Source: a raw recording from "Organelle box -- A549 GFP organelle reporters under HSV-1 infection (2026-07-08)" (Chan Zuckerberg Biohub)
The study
Live A549 human lung adenocarcinoma cells, each well carrying one GFP-tagged organelle marker, are left uninfected or infected with mCherry-tagged herpes simplex virus 1 (HSV-1) at MOI 3 and imaged on a spinning-disk confocal.

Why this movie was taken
It is one of 21 infected fields (wells B5, C5) filmed with this marker, alongside 14 uninfected fields (A5, D5), in a collection covering several organelles. It was not chosen for what it shows and may be uneventful. Top left: GFP-tagged ATP1B3, a plasma membrane marker, as a maximum projection that may not span the cells' whole depth. Top right: label-free phase, one plane. Bottom left: the virus's mCherry, which fills infected cells, one plane. Bottom right: Hoechst (DNA), one plane. Seven frames at 0, 3, 6, 9, 12, 15 and 18 h after virus was added; 0.351 µm per pixel. Cells can move, divide or detach unseen between frames. Fluorescence is shown at gamma 0.7 with contrast fixed across movies; the brightest parts can saturate. Bleaching, drift and focus are uncorrected. Fields of one well may overlap and are not independent replicates.

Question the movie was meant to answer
Over 18 h after virus is added, what, if anything, changes in the ATP1B3 signal, cell shape, viral mCherry and nuclei, and when?

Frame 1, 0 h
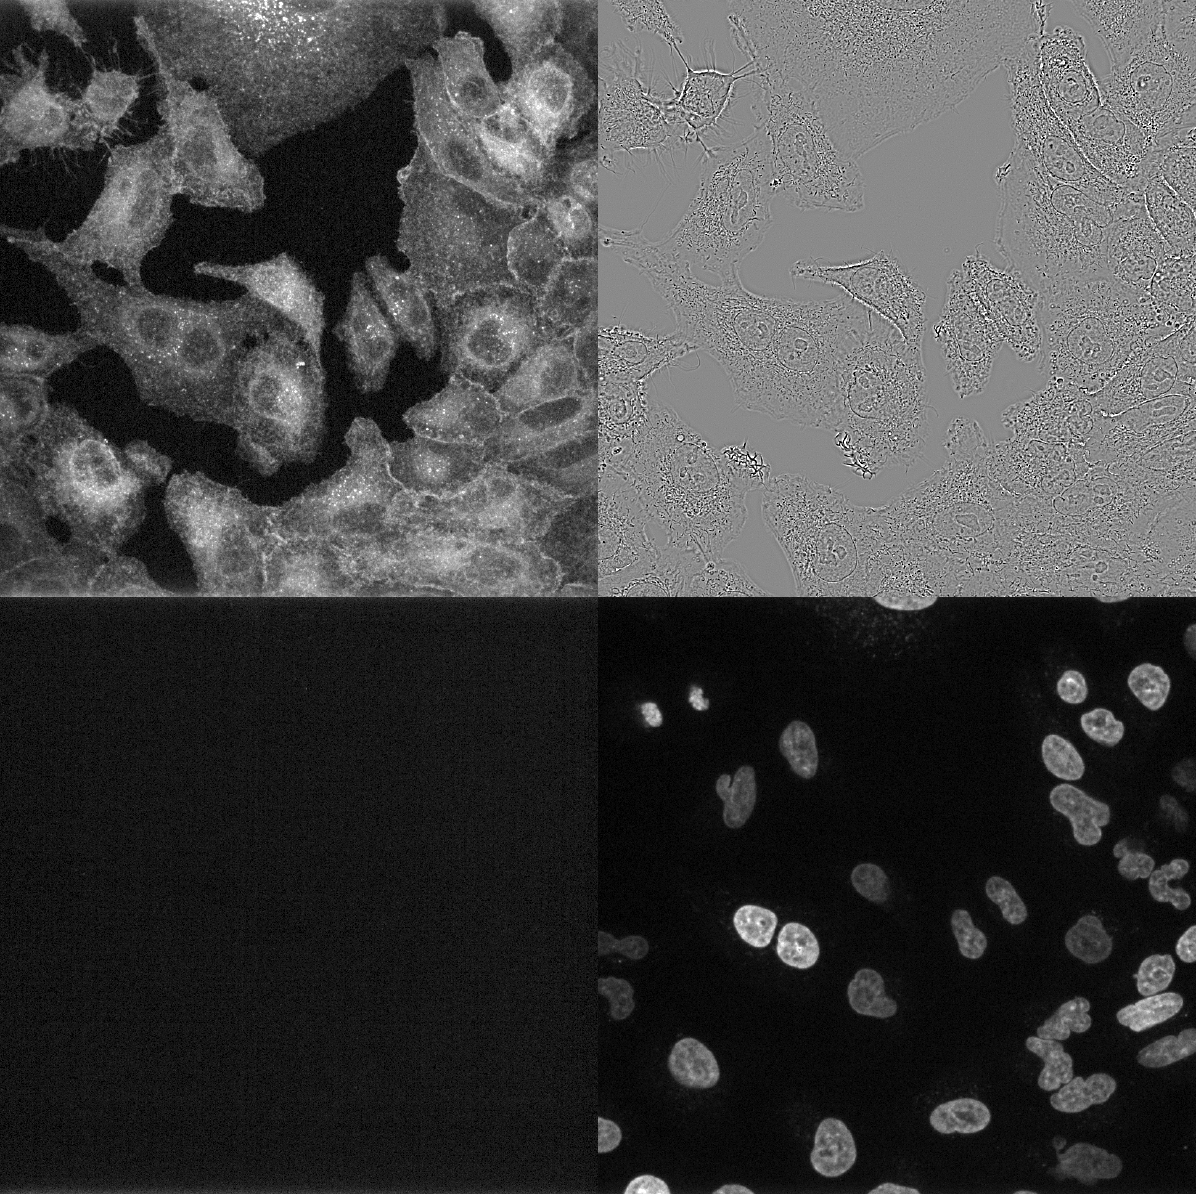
These A549 cells are lung epithelial tumour cells that spread on the substrate and join neighbours in loose sheets. ATP1B3 is the β3 subunit of the Na,K-ATPase: it pairs with the catalytic α subunit in the ER, helps it fold and accompanies it through the Golgi to the surface, where the pump exports sodium and imports potassium. The experiment asks how HSV-1 disturbs this. From other work, the virus fuses with the host membrane, sends its genome into the nucleus, shuts down much host protein synthesis, and remodels secretory membranes and cell adhesion.

At 0 h no cell has detectable viral mCherry, as expected before viral genes are expressed, so this frame serves as the baseline. Cells are flat and adherent, with open gaps between groups. ATP1B3 outlines free edges and contacts, but also forms puncta and a perinuclear haze, probably pump in transit through ER, Golgi and endosomes, plus upper and lower membrane superimposed by projection. Nuclei show textured interphase chromatin; several are lobed, and sizes vary widely. Two neighbouring cells at upper left have small, bright, compact nuclei and thin radiating fibres, probably daughters respreading after division, although shrinking, dying cells are possible.

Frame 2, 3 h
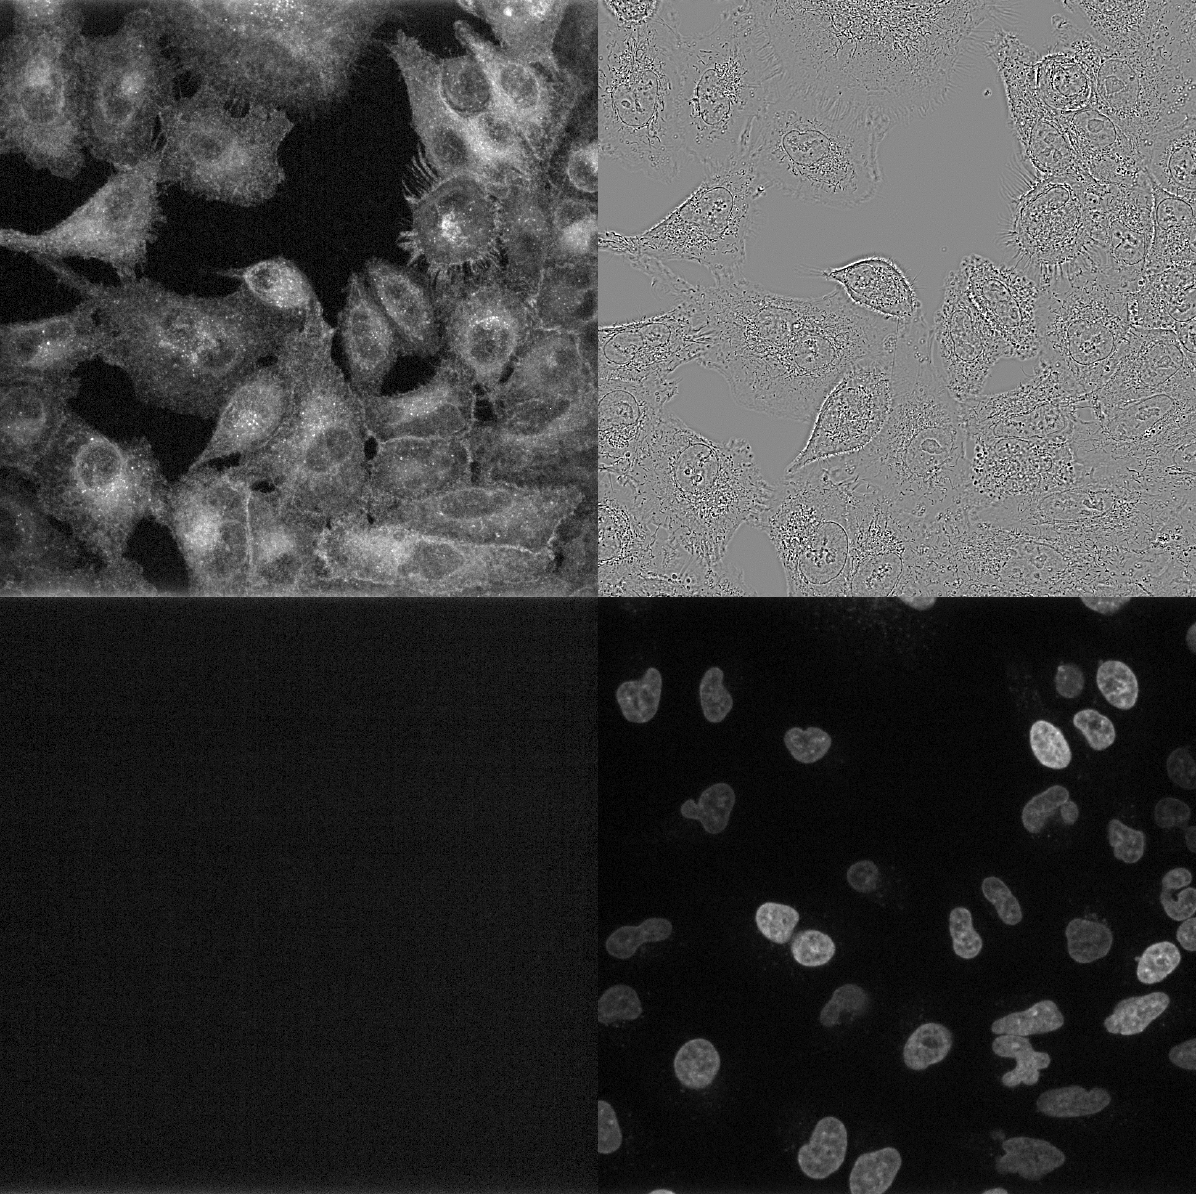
The cells are moving and reshaping, but none has detectable viral mCherry at 3 h. That does not exclude infection: in other work HSV-1 genomes reach the nucleus within the first hours, while a reporter still needs transcription, translation and fluorophore maturation.

The two compact cells at upper left have spread flat and their nuclei have enlarged, which favours daughters leaving division over dying cells. Other cells contract. A broad, dim cell beside the right-hand group has drawn in, leaving ATP1B3-lined retraction fibres still attached to the substrate, and its puncta now cluster near its lobed nucleus, probably endosomes or Golgi gathered as the cell shrank. A central cell has narrowed to a teardrop, while cells from below have advanced into the gap beside it.

ATP1B3 remains at contacts and around nuclei, so there is no field-wide loss of surface pump. Ordinary motility could explain these shape changes; early viral signalling is possible but unproven.

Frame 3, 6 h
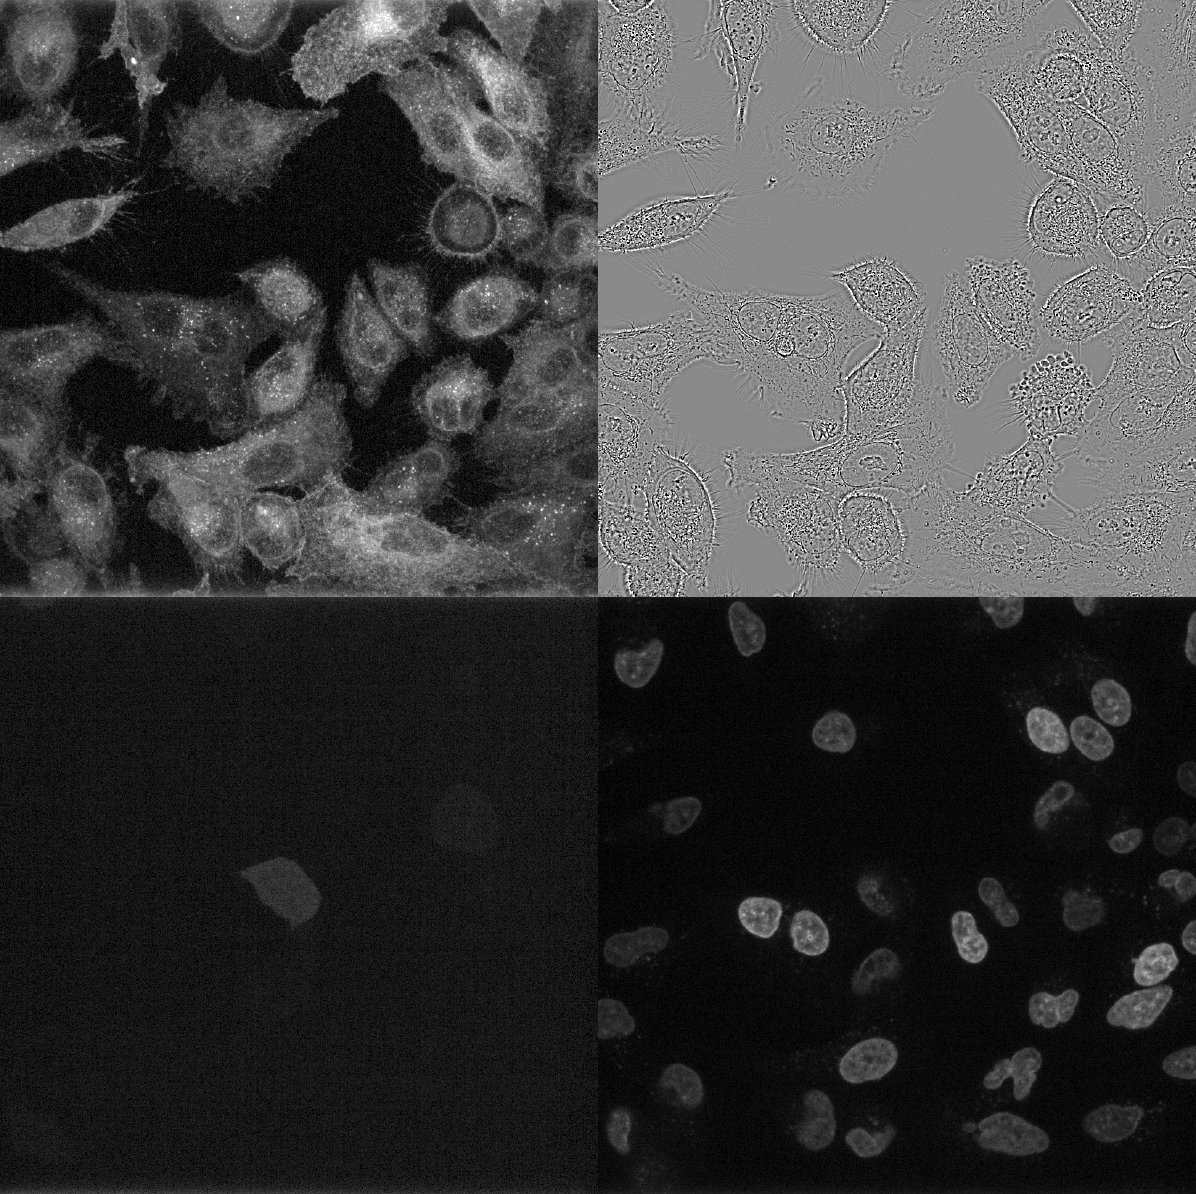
The first cells now show viral gene expression: mCherry fills the small central teardrop cell and, much more faintly, the rounded cell beside the right-hand group, a lower-left cell and one cut by the upper-left border. The teardrop and the right-hand cell had already contracted by 3 h, so their shape change may have been an early viral effect rather than ordinary motility, although two cells cannot settle it.

Contraction has spread to cells without clear mCherry. The very large cell at the top has drawn in from the open ground it covered; lower-right neighbours have pulled apart; a cell at the left has become a spindle with retraction fibres, and another has a blebbed surface around a lobed, uncondensed nucleus. Uninfected fields instead keep spreading over these hours, so infection still below mCherry detection probably explains much of this, through weakened adhesion or increased actomyosin contraction.

ATP1B3 still marks edges, but several cells, including the large binucleate one, show less haze and more distinct puncta. Mean cellular signal is down about a quarter since 0 h, against about a sixth in uninfected fields, so bleaching could account for much of the dimming so far. Most nuclei remain textured and intact.

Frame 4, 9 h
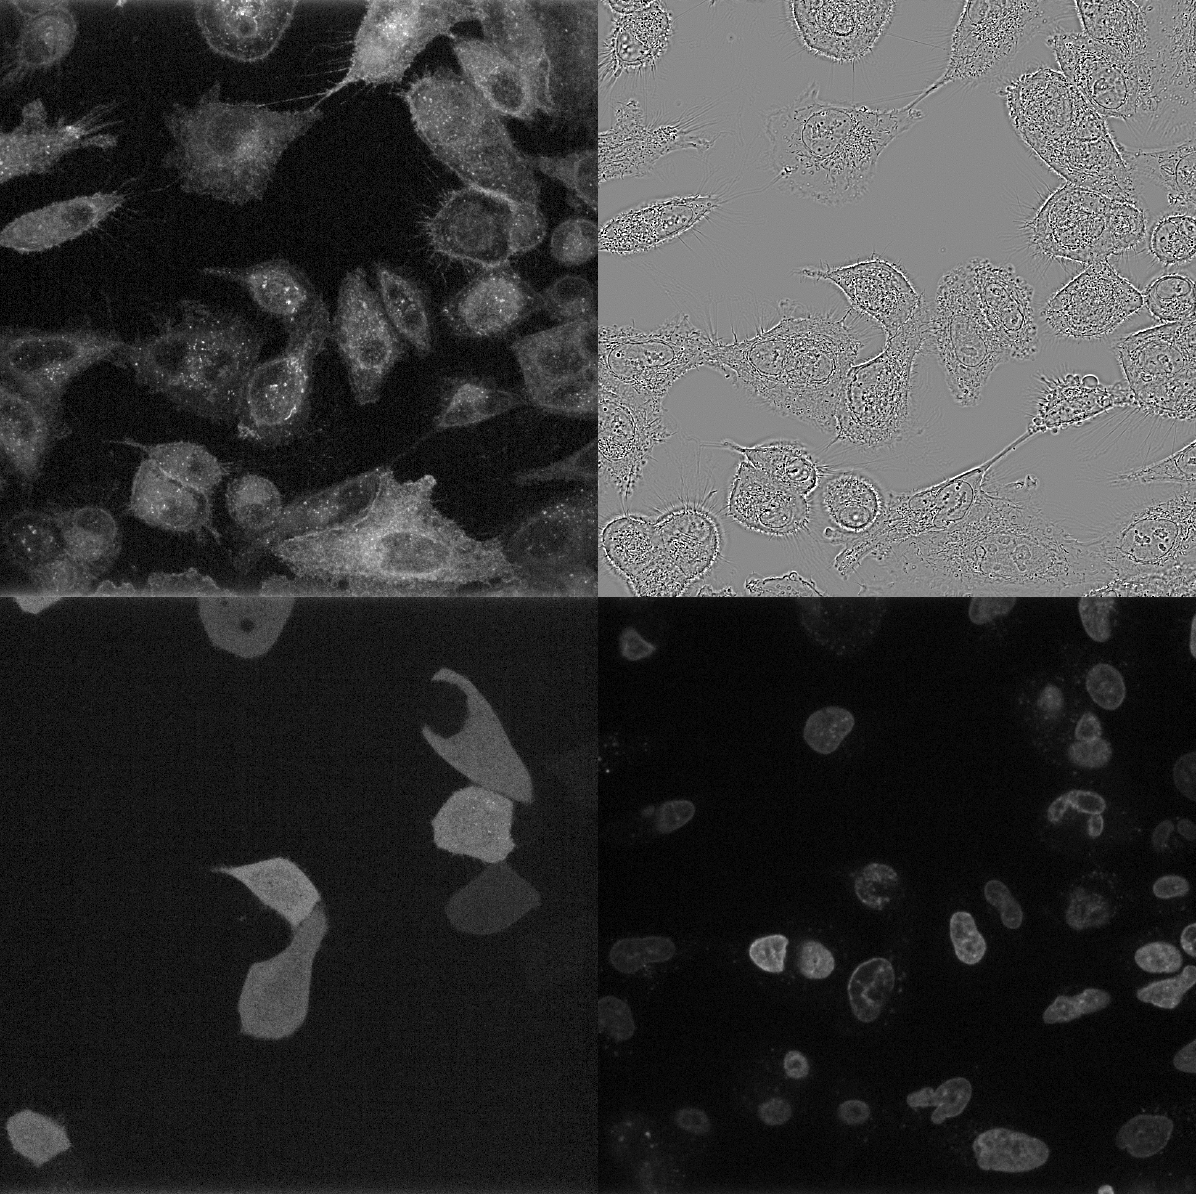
Viral gene expression is now accelerating but remains asynchronous: eight cells clearly contain mCherry and about three more show traces, against four at 6 h, and the teardrop cell has brightened. In the right-hand group, an expressing cell curves around a neighbour with at most a trace of signal, so adjacent cells are at different stages or differ in infection.

In the expressing cell below the teardrop, the nucleus has grown in section from roughly 175 to 300 µm² and its Hoechst signal now forms a rim around dim interior regions; the lobed nucleus of a right-hand expresser also shows rims around dim lobes, and the teardrop's is patchy. Viral replication compartments probably push host chromatin outward, as in other HSV-1-infected cells, where this accompanies nuclear enlargement [PMC6832731].

Adhesion keeps weakening beyond the expressing cells. At lower left, spread cells without detectable mCherry have rounded and their nuclei look smaller, while the binucleate cell has contracted. The blebbed cell has elongated and is strung between neighbours, still blebbing but with a textured nucleus, so it has not died.

ATP1B3 persists at edges, with prominent puncta in the central expressing pair, suggesting redistribution into endosomes or Golgi-derived membranes. Mean cellular signal has fallen by about 40%, more than twice the loss in uninfected fields, so some pump is probably also being lost.

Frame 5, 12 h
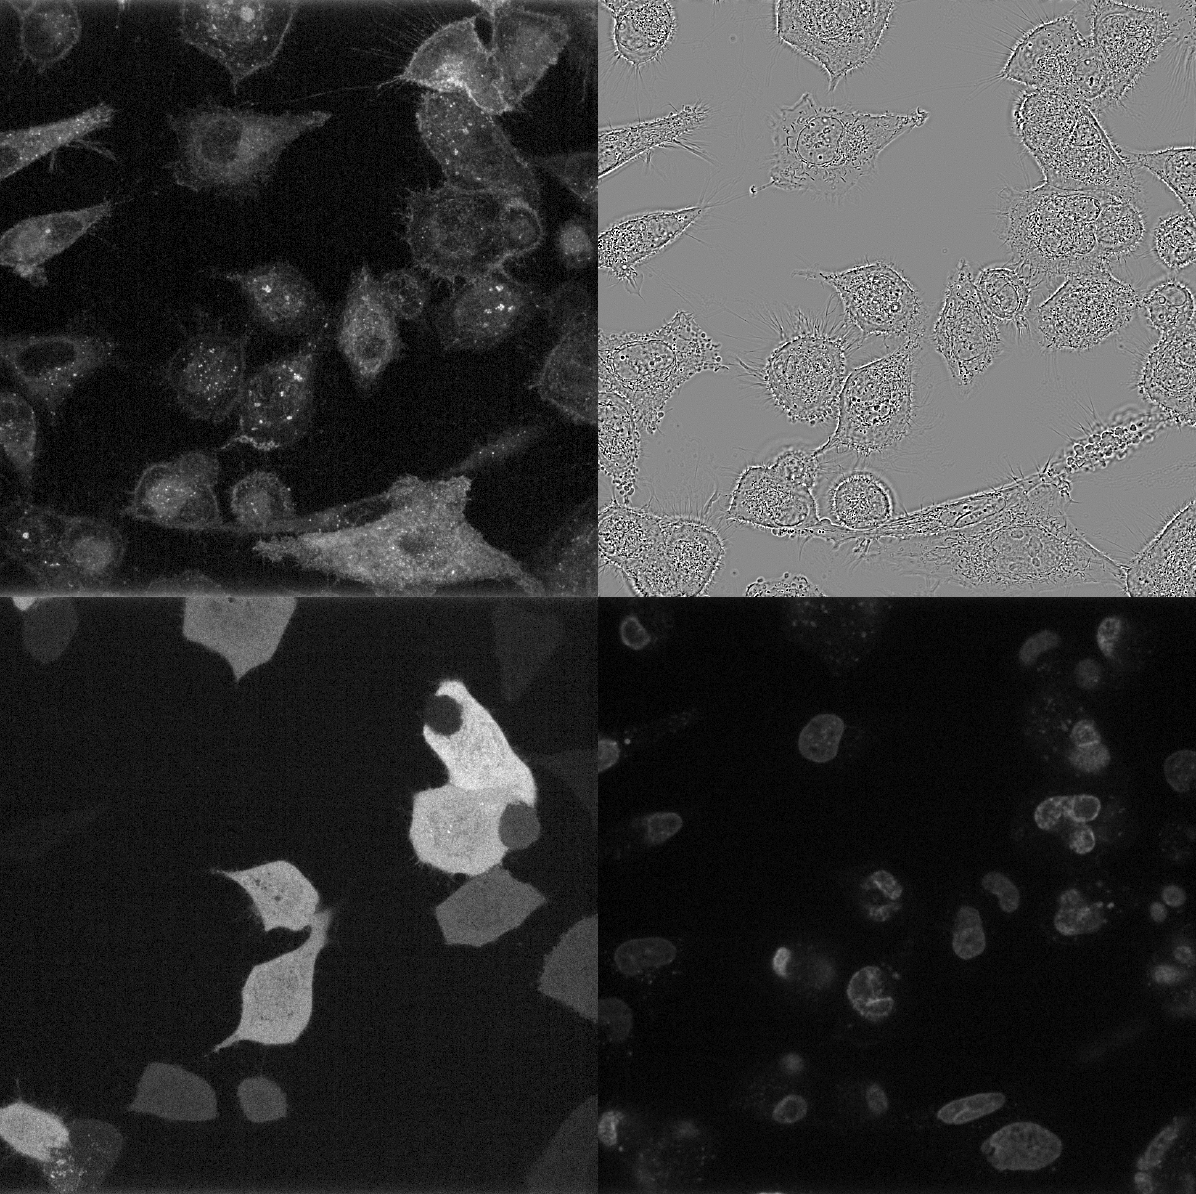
Viral gene expression has roughly doubled in extent: about nineteen cells now contain mCherry, and the earliest expressers are much brighter. The lower-left cells that had rounded without detectable mCherry by 9 h now express it, which supports rounding as a sign of infection below detection. The binucleate cell has also rounded onto retraction fibres and may follow. Rounding is not one-way, however: the top expressing cell has become angular, and one in the right-hand group has spread.

The blebbed cell is now failing to hold on. It hangs between its neighbours as a dim strand packed with blebs, lifted out of focus, with only a diffuse Hoechst smear, so it is detaching and may be dying.

In the central expressing pair, Hoechst signal is confined to patches and wedges around dim interiors, consistent with enlarging replication compartments displacing chromatin. These cells and a right-hand expresser carry larger, brighter ATP1B3 clusters over dim bodies, probably pump held in endosomes or disrupted Golgi. By contrast, the large spread cell at the bottom lacks clear mCherry, retains widespread ATP1B3 and has an intact nucleus. Because it shares the same illumination, and uninfected fields keep most of their signal, bleaching cannot explain the field's halved ATP1B3 or the clustering.

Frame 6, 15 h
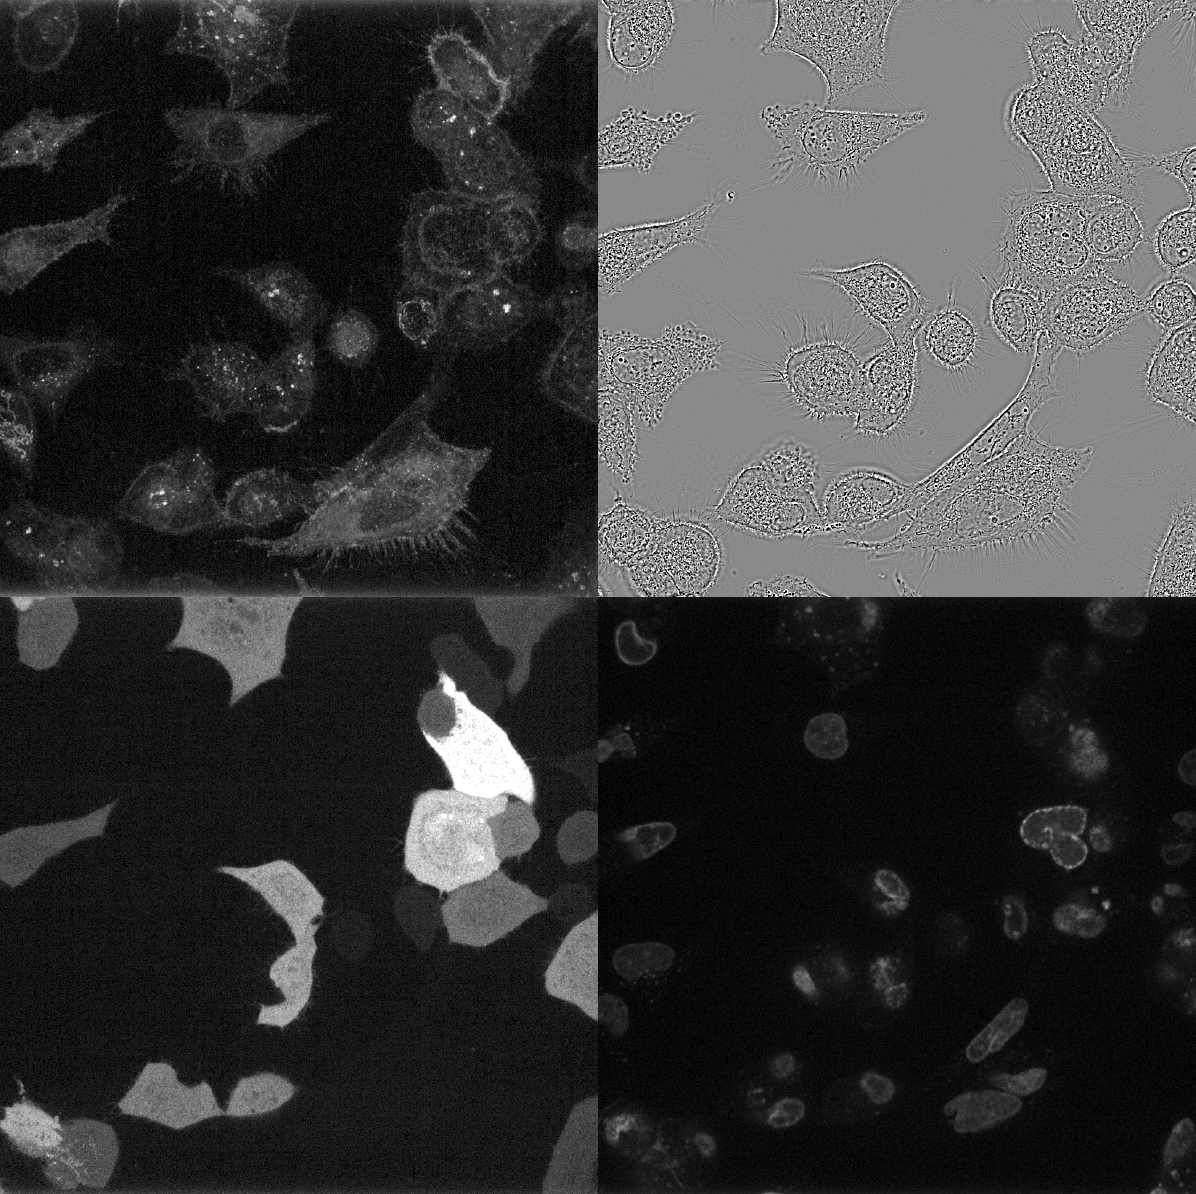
Viral gene expression keeps spreading to new cells while intensifying in established ones: about twenty-three cells now contain mCherry, and the brightest, in the right-hand group, saturates. The barely positive left spindle has become clearly positive. Two small cells between the central pair and the right-hand group show faint signal; one had already rounded and its partner now has too. An upper-right cell that drew in from a spread shape is also faintly positive.

That upper-right cell's ATP1B3 is concentrated in a continuous rim, so early expression leaves pump at the surface. Established expressers keep scattered bright clusters, consistent with internal retention. In one of the small cells, and in a left-edge cell without mCherry, ATP1B3 has instead formed a coarse mesh of strands.

In a right-hand expresser, the lobed nucleus has grown in section from roughly 400 to 530 µm², with a beaded Hoechst rim around a dim interior; an upper-left expresser's nucleus is a thin smooth rim. Replication compartments have probably pushed chromatin outward.

The rounded cell beside the central pair still lacks mCherry despite prominent puncta, so neither rounding nor puncta alone proves infection. The large bottom cell, also negative, has partly retracted onto fibres but keeps an intact nucleus. The blebbed strand has left its place, and a second, smaller nucleus lies against the bottom cell's own, so it was probably drawn onto that cell, though detachment is possible. One lower-left expresser has elongated again, so rounding remains reversible.

